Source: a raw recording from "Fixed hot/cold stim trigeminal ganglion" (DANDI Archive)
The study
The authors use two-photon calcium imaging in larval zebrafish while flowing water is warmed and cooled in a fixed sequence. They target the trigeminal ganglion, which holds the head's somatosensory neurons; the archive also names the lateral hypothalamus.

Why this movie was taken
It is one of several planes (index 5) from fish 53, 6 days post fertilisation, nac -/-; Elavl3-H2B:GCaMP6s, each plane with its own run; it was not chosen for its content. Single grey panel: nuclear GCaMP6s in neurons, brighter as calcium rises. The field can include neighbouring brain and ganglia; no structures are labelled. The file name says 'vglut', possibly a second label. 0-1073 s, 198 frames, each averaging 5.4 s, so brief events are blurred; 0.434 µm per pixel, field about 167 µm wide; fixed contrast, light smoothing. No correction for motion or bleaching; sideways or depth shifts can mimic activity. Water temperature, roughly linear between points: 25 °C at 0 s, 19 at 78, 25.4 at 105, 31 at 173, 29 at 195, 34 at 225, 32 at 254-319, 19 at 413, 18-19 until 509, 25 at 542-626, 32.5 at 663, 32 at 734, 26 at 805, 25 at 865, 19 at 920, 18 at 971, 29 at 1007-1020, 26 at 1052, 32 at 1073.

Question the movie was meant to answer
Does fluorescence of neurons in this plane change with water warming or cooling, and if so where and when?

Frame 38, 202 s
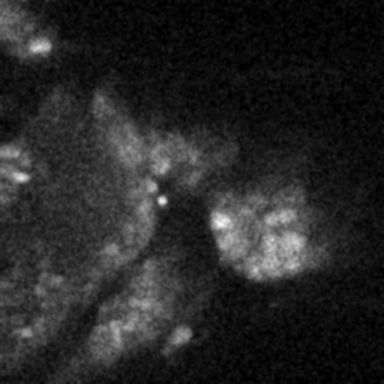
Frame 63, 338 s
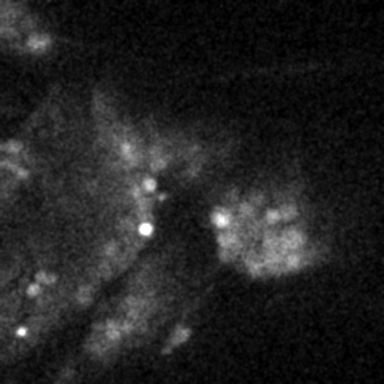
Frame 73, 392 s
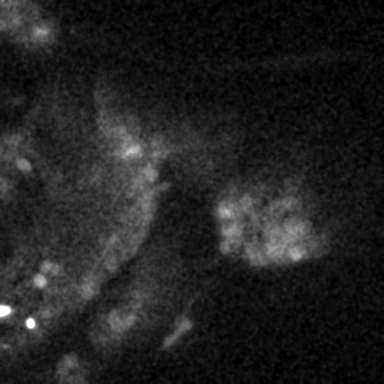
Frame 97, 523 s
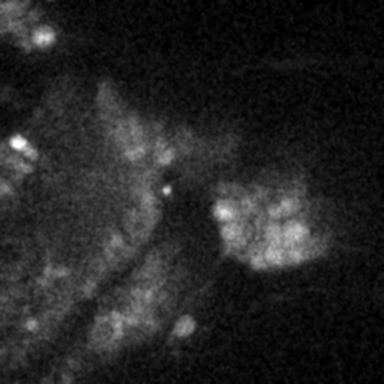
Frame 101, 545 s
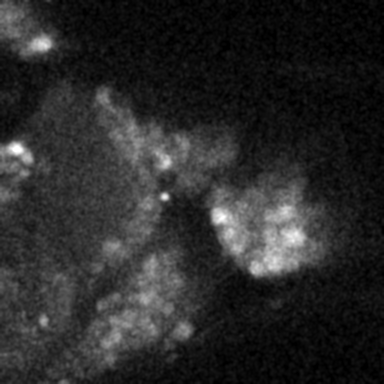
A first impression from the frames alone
The 'heat' neuron may respond to slight cooling within the warm range (a warm-OFF or small-drop signal). Seen in frames and notes: the brain-facing nucleus is high at 191-196 s (dip from 31 to 29 °C), at 223-256 s (just around and after the 34 °C peak, while water falls to 32 °C), from 686 s (slow sag after the 32.5 °C maximum), at 763-768 s (cooling through about 30 °C) and at 1040 s (29 falling to 27 °C). It is also slightly brighter at 332 s than at 305 s, and it is subdued on the rapid rise to 29 °C at 1008-1013 s. The upper-middle nucleus joins at 223 and 763 s. The notes call these heat responses, but many of the elevations fall on small drops from warmth, and the frame labelled 223 s may straddle the 225 s turn. Inference: the neurons could signal relief from heat or small decreases, active only above about 27 °C, rather than absolute heat. A heat threshold with adaptation and added spontaneous firing remains the main rival.

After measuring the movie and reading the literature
Heat cells linger as water cools; cause unresolved
In one young zebrafish, two heat-responsive cells in the probable face-sensing ganglion were brighter while warm water cooled than their neighbours' changes predicted, but they did not brighten reliably when cooling began, so lingering heat activity explains this at least as well as a relief signal.

The decisive tests, unaveraged timing at the heat peak and repeated small drops with steady focus, cannot be run here. The onset count speaks against a reliable cooling signal: 5 of 15 cell-events reach the 95th percentile, and 0 of 3 at the 734 s onset.

The tissue moves with the water. Ganglion displacement follows temperature at r = -0.98, bringing many nuclei into view together. The 163-196 s rise is largely shared, and the 1040 s rise occurs also in a neighbour, with a motion-like difference map. Display contrast clips the brain-facing cell completely at 223 s and mostly until 256 s, so its plateau during early cooling is uninformative. Averaging also hides whether the 223 s leap came before or after the 225 s peak.

That leap is real for the upper-middle cell, 277 to 560 and well above depth-matched frames. In plane 3 of the same fish, the cell at the matching position jumps from 569 to 829 at 212 s, while the water is still warming. Heat therefore drives it there; identity across planes is inferred. In the main movie the brain-facing cell also jumps at 686 s on a flat 32.4 C plateau.

Something remains for the first reader's idea. After correction for depth, the cooling-rate association in warm water is larger in both cells than at all 49 other ganglion sites, even without the peak. In plane 3 only 1 of 69 sites exceeds the upper-middle position. At 319-332 s the brain-facing cell rises from 418 to 481 while measured neighbours stay flat, the 99th percentile of corrected steps. Yet its raw step is only the 76th percentile, and its unclipped halo is flat. The shift test is loose: 3 of 49 and 6 of 69 ordinary sites pass it too.

So the seen part is a cell-specific excess during cooling in two cells of one fish, one of them with a partial repeat. The cause is untested. Slow decay and heat history produce the same association, and the holds before cooling were nearly as bright as the cooling itself. I favour that explanation at about 65%, with a true small-drop component near 20%.

The methods detect a clear cooling cell in fish 98, but it is silent on small drops and responds to larger cooling after long warmth. It is not a repeat.

The record reports no responses, and no source paper was found. The nearest paper opened, PMC7272120, describes separate warm-excited and warm-suppressed cool afferents in mice. Only a heat-excited cell also answering slight cooling would be new, and it is not established.

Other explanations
1. True response to small drops from warmth (about 20%). For: BF and UM top 49 of 49 sites, plane-3 UM beats 68 of 69; 319 s step 99th (BF) and 96th (UM) percentile, 92nd in plane 3. Against: 5 of 15 onsets, 0 of 3 at 734 s; rise at 686 s on a flat plateau; plane-3 leap before the peak; flat BF halo; raw 319 s steps unremarkable.
2. Depth motion and clipping alone (about 15%). For: dy follows temperature (r = -0.98), some ordinary sites also pass the circular-shift test, UM2 too. Against: UM is 54% above depth-matched frames at 223-245 s, and the excess ranks highest in just these cells.
3. Spontaneous bursts on heat activity (included in the 65%). For: BF jumps at 288, 686 and 719 s without a cooling onset.
4. Sensor lag: movement lags recorded temperature by about 4-6 s, so the fish may still be warming in the 223 s frame (inference).

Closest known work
PMC7272120 (passages opened; mouse forepaw C-fibres): warm excites one population and suppresses cool-driven ongoing firing of another. Same: primary afferents signalling changes near warmth. Different: mouse limb, no heat-excited cell that also rises on slight cooling in the passages read. Left as new: only the mixed heat-plus-small-drop cell, which is not established here. PMC9946826 (abstract only, not opened): mouse cortical cells responding to cooling and/or warming. Haesemeyer and colleagues 2018, zebrafish trigeminal heat types, is recalled only and was not found or read.

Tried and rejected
Not possible here: unaveraged frames at the heat peak, repeated small drops with focus held, unclipped BF data. Depth-matched frames: BF +6% at 321-345 s, +18% at 750-772 s, -17% at 642-660 s, but matches reuse other cooling frames. Clip-free halo: flat at 319 s, itself depth sensitive. Site-wise comparison came out against my first 'not supported' verdict, so I moved to 'cannot tell'; 4 of 69 plane-3 sites also reach 2 of 5 onsets, and 41 of 69 match or beat plane-3 UM at 734 s. Generic cooling cells were not counted as repeats: the fish 98 cell at (138,231) reaches dF/F 5.7 near 26 C and 3.3 near 27 C after long warm holds but 0.1, 0.2 and 0.0 in the three small-drop windows.

